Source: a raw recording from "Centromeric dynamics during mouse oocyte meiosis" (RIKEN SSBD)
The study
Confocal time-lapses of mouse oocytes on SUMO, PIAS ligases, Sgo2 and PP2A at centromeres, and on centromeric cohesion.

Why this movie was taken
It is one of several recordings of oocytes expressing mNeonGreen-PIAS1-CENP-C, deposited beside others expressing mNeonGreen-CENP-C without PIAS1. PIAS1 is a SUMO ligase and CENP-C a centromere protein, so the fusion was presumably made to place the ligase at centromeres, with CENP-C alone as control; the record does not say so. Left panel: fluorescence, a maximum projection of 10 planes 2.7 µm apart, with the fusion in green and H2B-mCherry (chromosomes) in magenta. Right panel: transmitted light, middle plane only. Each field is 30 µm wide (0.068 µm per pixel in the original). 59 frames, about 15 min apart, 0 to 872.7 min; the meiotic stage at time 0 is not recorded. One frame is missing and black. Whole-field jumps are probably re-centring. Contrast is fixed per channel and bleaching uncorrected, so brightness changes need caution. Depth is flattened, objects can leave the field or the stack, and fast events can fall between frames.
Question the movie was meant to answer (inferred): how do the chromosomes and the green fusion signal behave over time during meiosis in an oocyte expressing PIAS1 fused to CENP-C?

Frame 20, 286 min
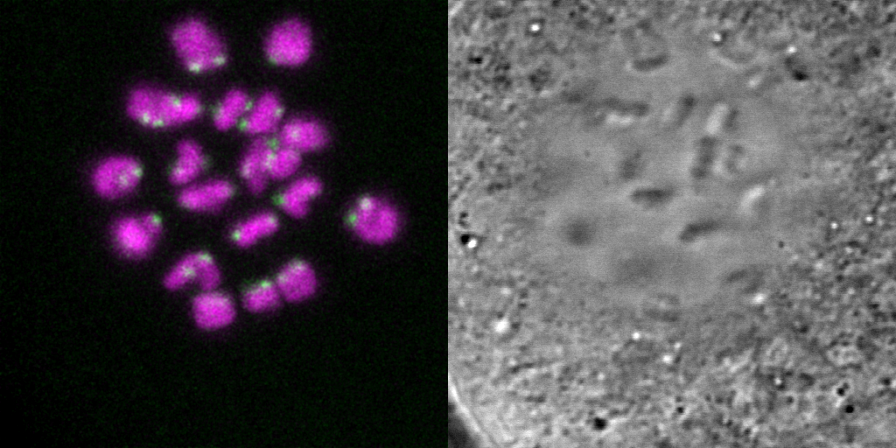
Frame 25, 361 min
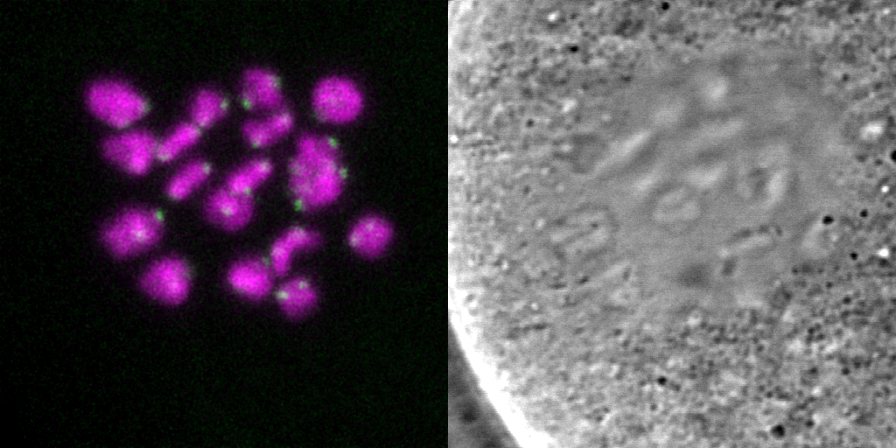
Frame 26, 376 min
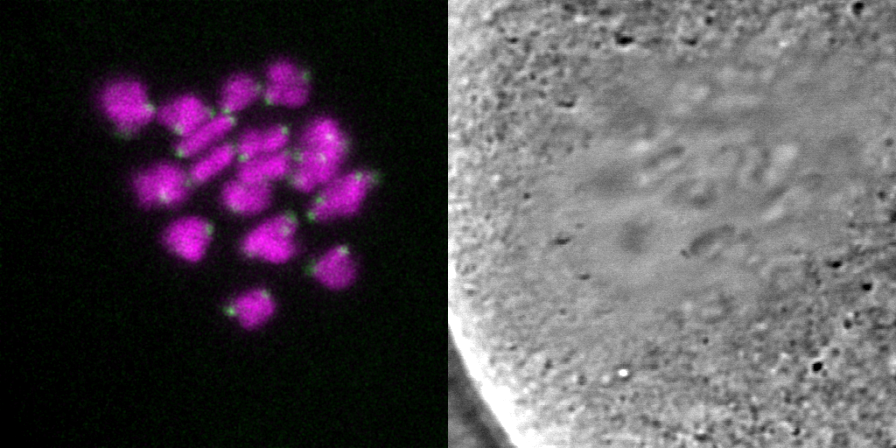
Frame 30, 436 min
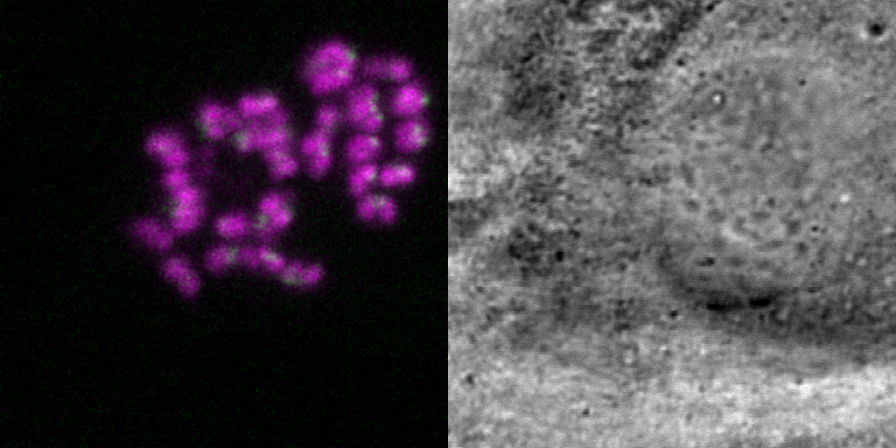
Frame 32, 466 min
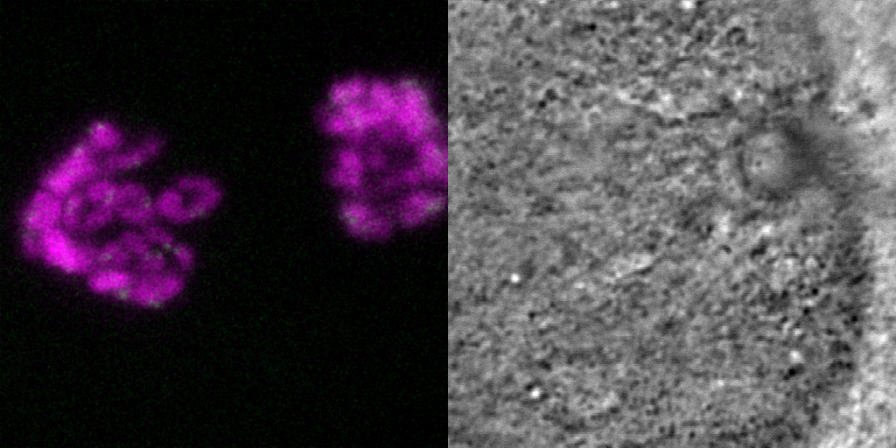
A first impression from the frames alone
Homologues separate although no tight metaphase I plate was sampled. Seen: at 346-376 min several inner bivalents are parallel rods, but they are staggered and surrounded by round bivalents with centromeres facing inward. At 391 min the axes diverge again and one bivalent lies below the group. By 421 min thinner bodies fill the group, and at 436 min there are two sets about 10 µm apart. Known: checkpoint signalling from unattached kinetochores delays separase, but mouse oocytes tolerate a few misaligned bivalents. Inference: here most bivalents, not just a few, looked unaligned, so the fusion may weaken the checkpoint or may let kinetochores count as attached without orderly tension. Earlier notes report two sibling PIAS1 oocytes dividing at about the same time, while two CENP-C-only oocytes aligned earlier and did not divide.

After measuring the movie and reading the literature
Egg chromosomes part before lining up neatly
In one mouse egg cell carrying a SUMO-attaching enzyme fused to a centromere protein, paired chromosomes separated within 15 minutes of an image in which they looked loosely scattered, but a tilted view may explain much of the scatter and mouse eggs are already known not to wait for perfect alignment.

The tests that would decide this cannot be run here: there is no 3D, no checkpoint marker, no CENP-C-only cell that divides, and only one frame per 15 min. What follows is about one oocyte, set beside five others.

In meiosis I, paired homologues normally gather at the spindle equator before separating. In this PIAS1-CENP-C oocyte no tight plate was sampled. From 346 to 406 min the bivalents are staggered short rods and rounded bodies, one lying apart; by 421 min thinner bodies fill the group and by 436 min there are two sets. The smallest projected spread in the last five frames is 3.5-4.3 µm, against 2.0-2.7 µm for a plain plate in a CENP-C-only oocyte.

Projection could have produced much of this. A second CENP-C-only oocyte reads 3.4-3.9 µm, then narrows strongly at later frames, as a turned plate would. In our oocyte the separating sets show as rings, so its spindle is tilted. After trimming outliers, the group narrowed to 7.7 µm at 391 min, no wider than a nearly aligned sibling just before division (7.9 µm), then widened to 9.4 µm. This counts against 'most bivalents unaligned'. The stray bivalent and in-plane staggered rods suggest that some misalignment was real, which is inference.

All three other PIAS1-CENP-C oocytes also divided: one nearly aligned, one with a core and a single far bivalent, one as an open ring. The three oocytes of one session separated between the same pair of samples, 391 and 421 min, whatever their alignment. Neither of two CENP-C-only oocytes divided by 873 min, although both formed plates. The 4 of 4 against 0 of 2 contrast is seen; its cause is untested. The fusion might release the checkpoint, or CENP-C alone, at its dose, might hold oocytes in metaphase.

Mouse oocytes are known not to wait for every bivalent. The nearest paper opened shows 40% of HSET-overexpressing oocytes entering anaphase with unaligned chromosomes, and another calls the checkpoint response to a few misaligned chromosomes weak. Onset about 6.3 h after nuclear breakdown is not strikingly early. What is left as new is only the construct, in one oocyte. The best reading is alignment-tolerant anaphase seen obliquely. The source paper was not found, so whether it reports this is unknown.

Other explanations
(1) The PIAS1 fusion weakens the checkpoint or lets kinetochores count as attached without tension: about 12%. For: 4 of 4 PIAS1 oocytes divide against 0 of 2 controls. Against: 1 of 4 (L1) divided nearly aligned and L6 had only one clear outlier; onset at about 6.3-7 h is not strikingly early (extrusion 7.5-9.5 h in one strain; extrusion follows onset and strain differs). No checkpoint readout.
(2) Full plate seen obliquely: about 18%. For: overlap with turned L17, rings at frames 30-31, core narrowing to 7.7 µm at frame 27. Against: stray bivalent, staggered in-plane rods.
(3) Brief tight plate missed between 406 and 421 min: about 10%. For: 15 min gap, narrowing until frame 27. Against: width rises again to 9.4 µm and coherence is 0.06 at frame 28.
The control arrest may come from CENP-C overexpression, dose, imaging damage or choice of deposited cells. A drug added near 400 min is not excluded by the record, but nothing supports it.

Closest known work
Nearest: PMC5797964 (opened at passages). Live mouse oocytes overexpressing HSET enter anaphase I with unaligned chromosomes (40%), with a modest delay. Same: anaphase from an incomplete plate. Differs: motor protein, measured controls. Left as new: only the construct, in one oocyte.
PMC3898714 (opened at passages): weak checkpoint response to a few misaligned chromosomes; its reference list includes Lane, Gui and Homer, and Sebestova papers on timing by attachment rather than alignment (titles only). Differs: few strays, no PIAS1.
PMC2082075 (opened at passages): Mad2 reduction speeds polar body extrusion by 33 min. Differs: checkpoint gene dose.
PMC3220673 (opened at passages): one bivalent delays anaphase in half oocytes, the opposing view.
PMC11496499 (search opening only): mutating the Aurora-B SUMO site disturbs alignment. Differs: SUMO loss on one substrate.
PMC10172491 and PMC8013787 (opened at passages): SUMO at centromeres and cohesin deprotection; nothing on PIAS1-CENP-C in the passages read.

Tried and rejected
Minor-axis spread and trimmed core width as stand-alone alignment tests: rejected, because L17 reaches the same values. Trimmed width is not immune to outliers: L6 reads 6.8 µm at frame 26, then 12.1 µm at frame 28. My first draft said there was no convergence before anaphase; a check contradicts this and it is withdrawn. Automatic rod pairing: too sparse, found no rods in most L14 plates, so stretch was not compared. H2B balance of the separating sets: near equal at frames 33-34, but edge-cut and projected, so no missegregation claim. Splicing: none noticed; main frame 5 and L1 frame 28 are black.

